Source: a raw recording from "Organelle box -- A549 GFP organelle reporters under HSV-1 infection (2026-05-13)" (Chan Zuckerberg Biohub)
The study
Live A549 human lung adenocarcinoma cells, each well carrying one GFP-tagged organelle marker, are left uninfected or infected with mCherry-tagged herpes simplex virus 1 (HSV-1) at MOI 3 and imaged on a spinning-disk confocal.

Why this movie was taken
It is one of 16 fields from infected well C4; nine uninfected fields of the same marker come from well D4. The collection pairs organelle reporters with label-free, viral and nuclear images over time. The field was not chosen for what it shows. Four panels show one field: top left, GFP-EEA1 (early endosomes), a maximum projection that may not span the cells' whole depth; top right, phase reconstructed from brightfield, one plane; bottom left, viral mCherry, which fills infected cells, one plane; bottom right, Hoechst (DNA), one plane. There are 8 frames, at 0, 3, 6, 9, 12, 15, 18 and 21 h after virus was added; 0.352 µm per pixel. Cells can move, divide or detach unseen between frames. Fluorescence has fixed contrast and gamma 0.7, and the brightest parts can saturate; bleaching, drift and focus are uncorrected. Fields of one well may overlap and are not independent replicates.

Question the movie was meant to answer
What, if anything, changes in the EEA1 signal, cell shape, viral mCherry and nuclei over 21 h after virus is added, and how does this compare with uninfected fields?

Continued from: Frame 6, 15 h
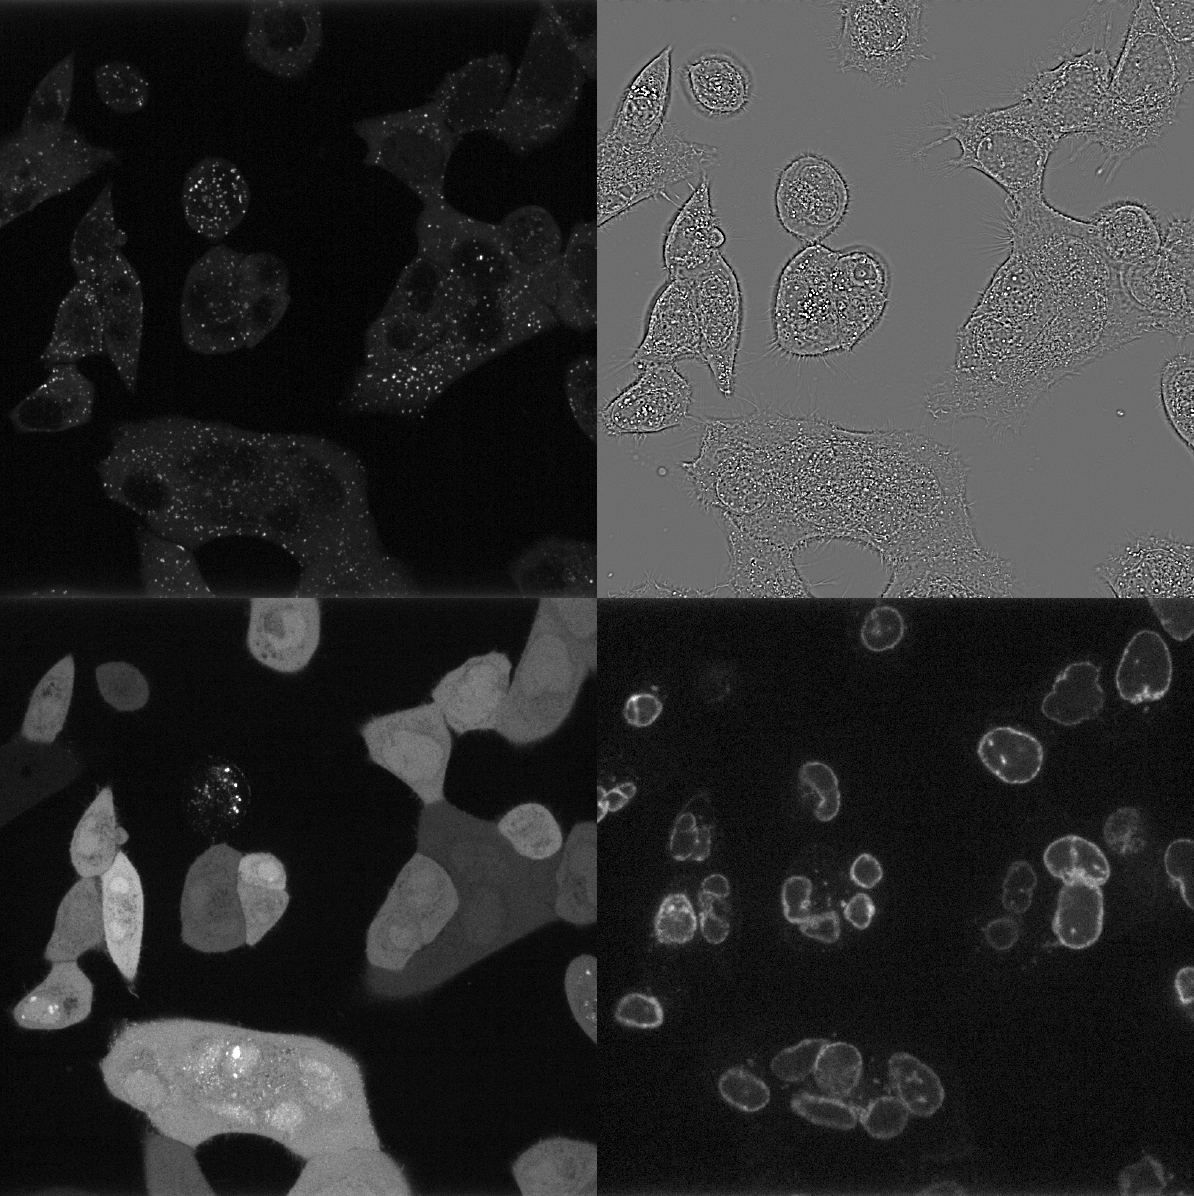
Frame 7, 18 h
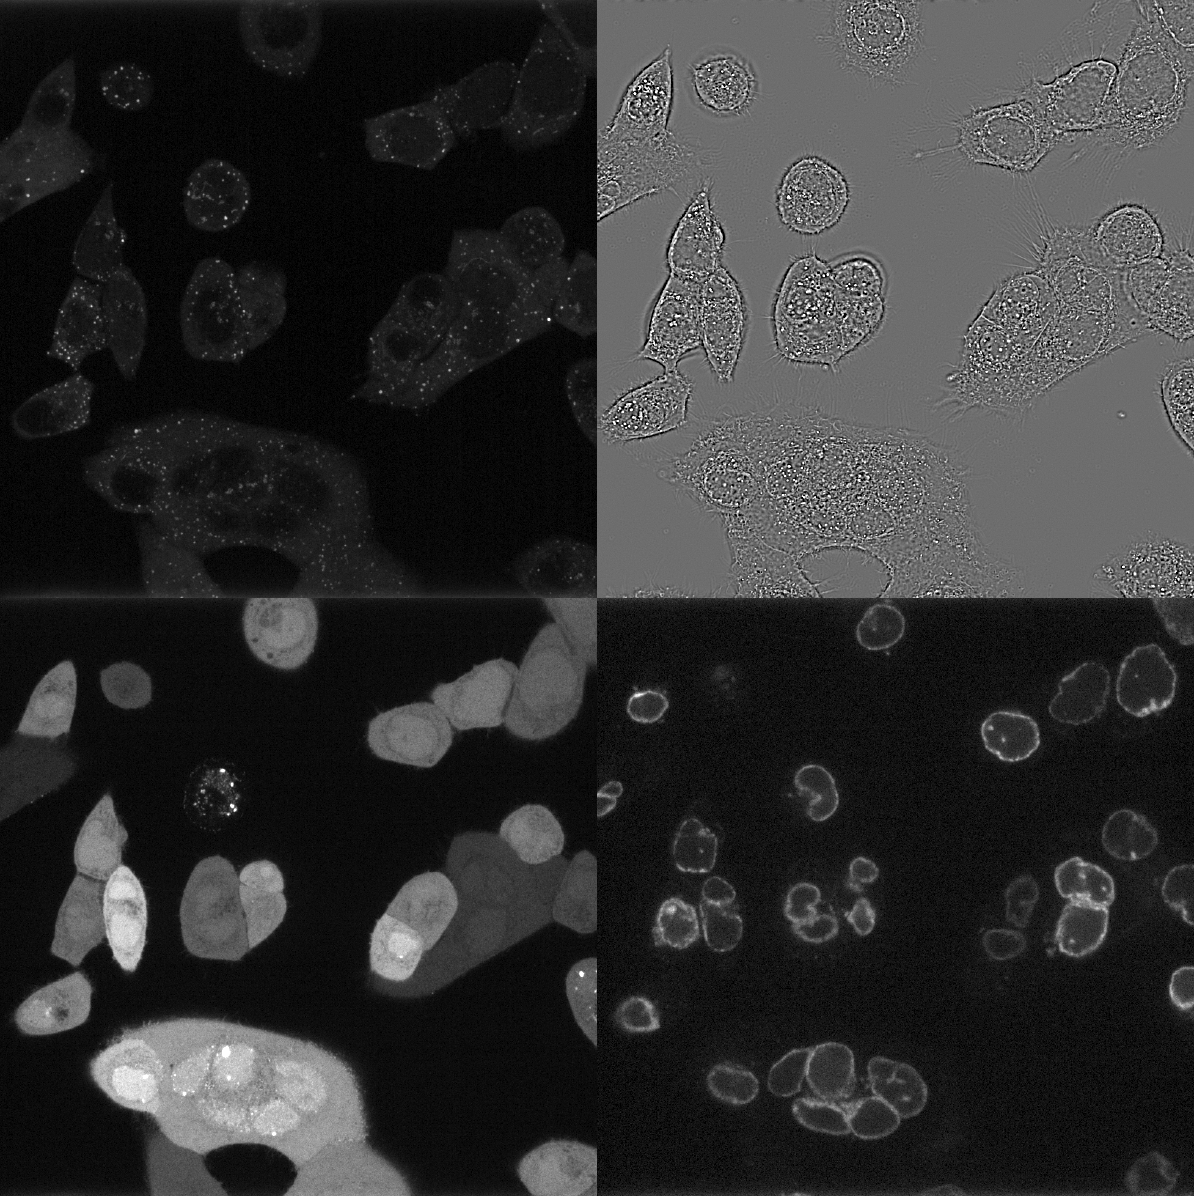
Late viral protein accumulation is exposing cell boundaries that equal labelling had hidden. In the right patch, the lower half of the evenly labelled pair has brightened, especially its nucleus, and now meets its dimmer partner at a sharp straight edge. At the left end of the lower body, the late-starting nucleus sits in its own brighter outline. These are probably separate cells that had caught up with their neighbours, so matching mCherry is weak evidence of shared cytoplasm. The central cluster of nuclei, packed slightly more tightly, still lacks visible internal boundaries and remains the best candidate syncytium.

mCherry rises strongly in the nuclei of the brightest left cell, consistent with nuclear accumulation of viral protein. Adhesion keeps weakening: the upper-right polygonal cell has lost its bridge to the right patch and rounded.

EEA1 puncta now fade sharply in the right patch too, losing about half their contrast, but gather between nuclei in the lower body and are clearer in the central group, arguing against uniform loss. The coarse-endosome cell keeps its mCherry foci within an enlarging, rimmed nucleus, without diffuse fill, and its EEA1 puncta are fewer and dimmer.

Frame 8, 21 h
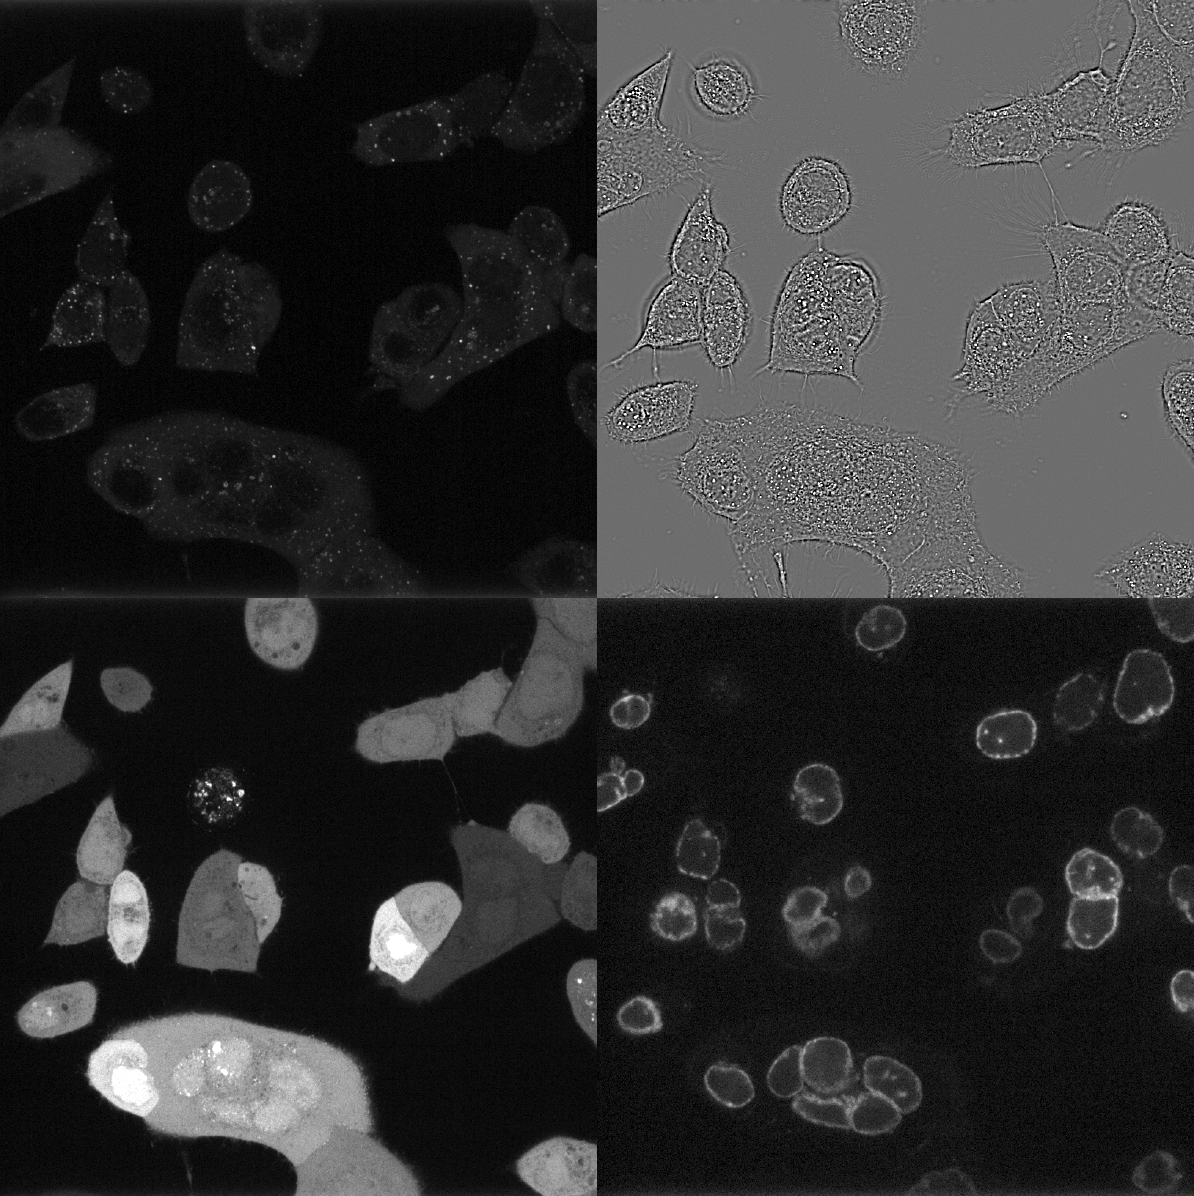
Viral protein output is now splitting between cells: the earliest expressers have been level since 12–15 h, while the latest risers surge. The lower cell of the right pair and the late-starting cell at the left of the lower body brighten sharply in mCherry, their nuclei reaching saturation, with boundaries intact. The lower-right neighbour also shows a clear mCherry edge. The central nuclear cluster remains the candidate syncytium.

Adhesion loss is not steadily progressive. The upper-right cell has lengthened and has a thin strand to the right patch, and the central group has respread into corners, although the lower body's left-hand extension has withdrawn.

EEA1 puncta in the dim right-patch cytoplasm are fewer but slightly coarser, sparse in the surging cell beside it, and gathered between nuclei in the lower body. Field-wide they are down to about 2.2 per 100 µm² of cell, while cytosolic haze has dropped little. Uninfected fields hold near 7.8 with a similar small fall in haze, so bleaching is not the main cause; EEA1 leaving endosomes, or fewer early endosomes, fits better. The speckled cell gains mCherry foci, mostly within its rimmed and now larger nucleus, still without strong diffuse fill. Chromatin rims persist here and are essentially absent from uninfected nuclei, so they, like the endosome loss, accompany infection, although only one well stands on each side.

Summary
A549 cells sort internalised cargo through EEA1-positive early endosomes, while HSV-1 delivers its genome to the nucleus and redirects gene expression. At 0 h the cells were mostly spread, with abundant separate endosomes and no detectable viral mCherry. Two cells became faintly positive at 3 h, as EEA1 puncta across the field grew fewer and coarser. By 6 h cells had retracted into islands with retraction fibres, some nuclei had lost central Hoechst signal, and mCherry foci had appeared within one nucleus. Viral mCherry spread unevenly at 9 h and reached most cells by 12 h, when many nuclei carried chromatin rims. In other cells such rims form as HSV-1 replication compartments enlarge and displace host chromatin (PMC6832731), although no viral replication marker confirms it here. From 9 h EEA1 puncta became sparser and dimmer overall, with different timing among cells and local clusters persisting or reappearing, while cytosolic haze largely remained. Late starters surged in mCherry up to 21 h, while the earliest expressers had levelled off by 12–15 h. Some cells respread, so adhesion loss was partly reversible, and most remained attached at 21 h.

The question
Yes, all four change, and the uninfected fields do not follow. Viral mCherry rises from undetectable at 0 h to faint in two cells at 3 h, nearly field-wide by 12 h and saturating in a few cells at 21 h; it stays at background in three uninfected fields. Cell cover falls from 74% to 40% of the field, mostly before 9 h, whereas uninfected cells spread and multiply to 85–90%. EEA1 puncta fall from 7.3 to 2.2 per 100 µm² of cell and lose half their contrast, after brief coarsening at 3–6 h; uninfected fields stay at 7.7–8.0 and lose about a sixth of their contrast. Haze falls by a similar modest amount in both, so bleaching is not the main cause. Hoechst shifts from textured nuclei to rims in roughly a third to half of measured nuclei at 15–21 h, against 3% or fewer in uninfected fields; the fall in overall Hoechst brightness occurs in both. Uninfected fields contain dividing cells and gain nuclei; no mitosis was seen in this field, where the count stays near 30. A second infected field matches on endosomes, cover and rims. The EEA1 change does not follow mCherry level cell by cell, and one infected well against one uninfected well cannot exclude a well effect.

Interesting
1. Late starters overtake early ones. The right-pair cell and the cell at the left of the lower body were darker than their neighbours at 12 h and among the brightest at 21 h. They may have received high viral doses from neighbours, or had early restraint lifted. The surge is certain, its cause speculative. Blocking secondary spread with neutralising antibody after entry, with frequent imaging, would test this.

2. Nuclei in the lower body draw together mainly between 6 and 12 h and stay clustered to 21 h, with EEA1 puncta between them from 18 h. Shared cytoplasm could let microtubule motors draw nuclei and endosomes together, although the viral protein ICP0 dismantles microtubules in infected cells (PMC2882321); retraction of the whole body could also do it. I am moderately confident of the clustering, less of a syncytium. Membrane labelling, mixed-colour cells and nocodazole would test it.

3. One rounded cell shows mCherry foci from 9 h without diffuse fill. Most of the brightest signal lies inside a nucleus that is already rim-like at 9 h, and the foci do not coincide with EEA1 puncta. This fits nuclear accumulation in an atypical or restricted infection better than ingestion of viral material. Confidence in the nuclear position is high, in its meaning low. ICP4 or ICP8 staining with a z-stack would test it.

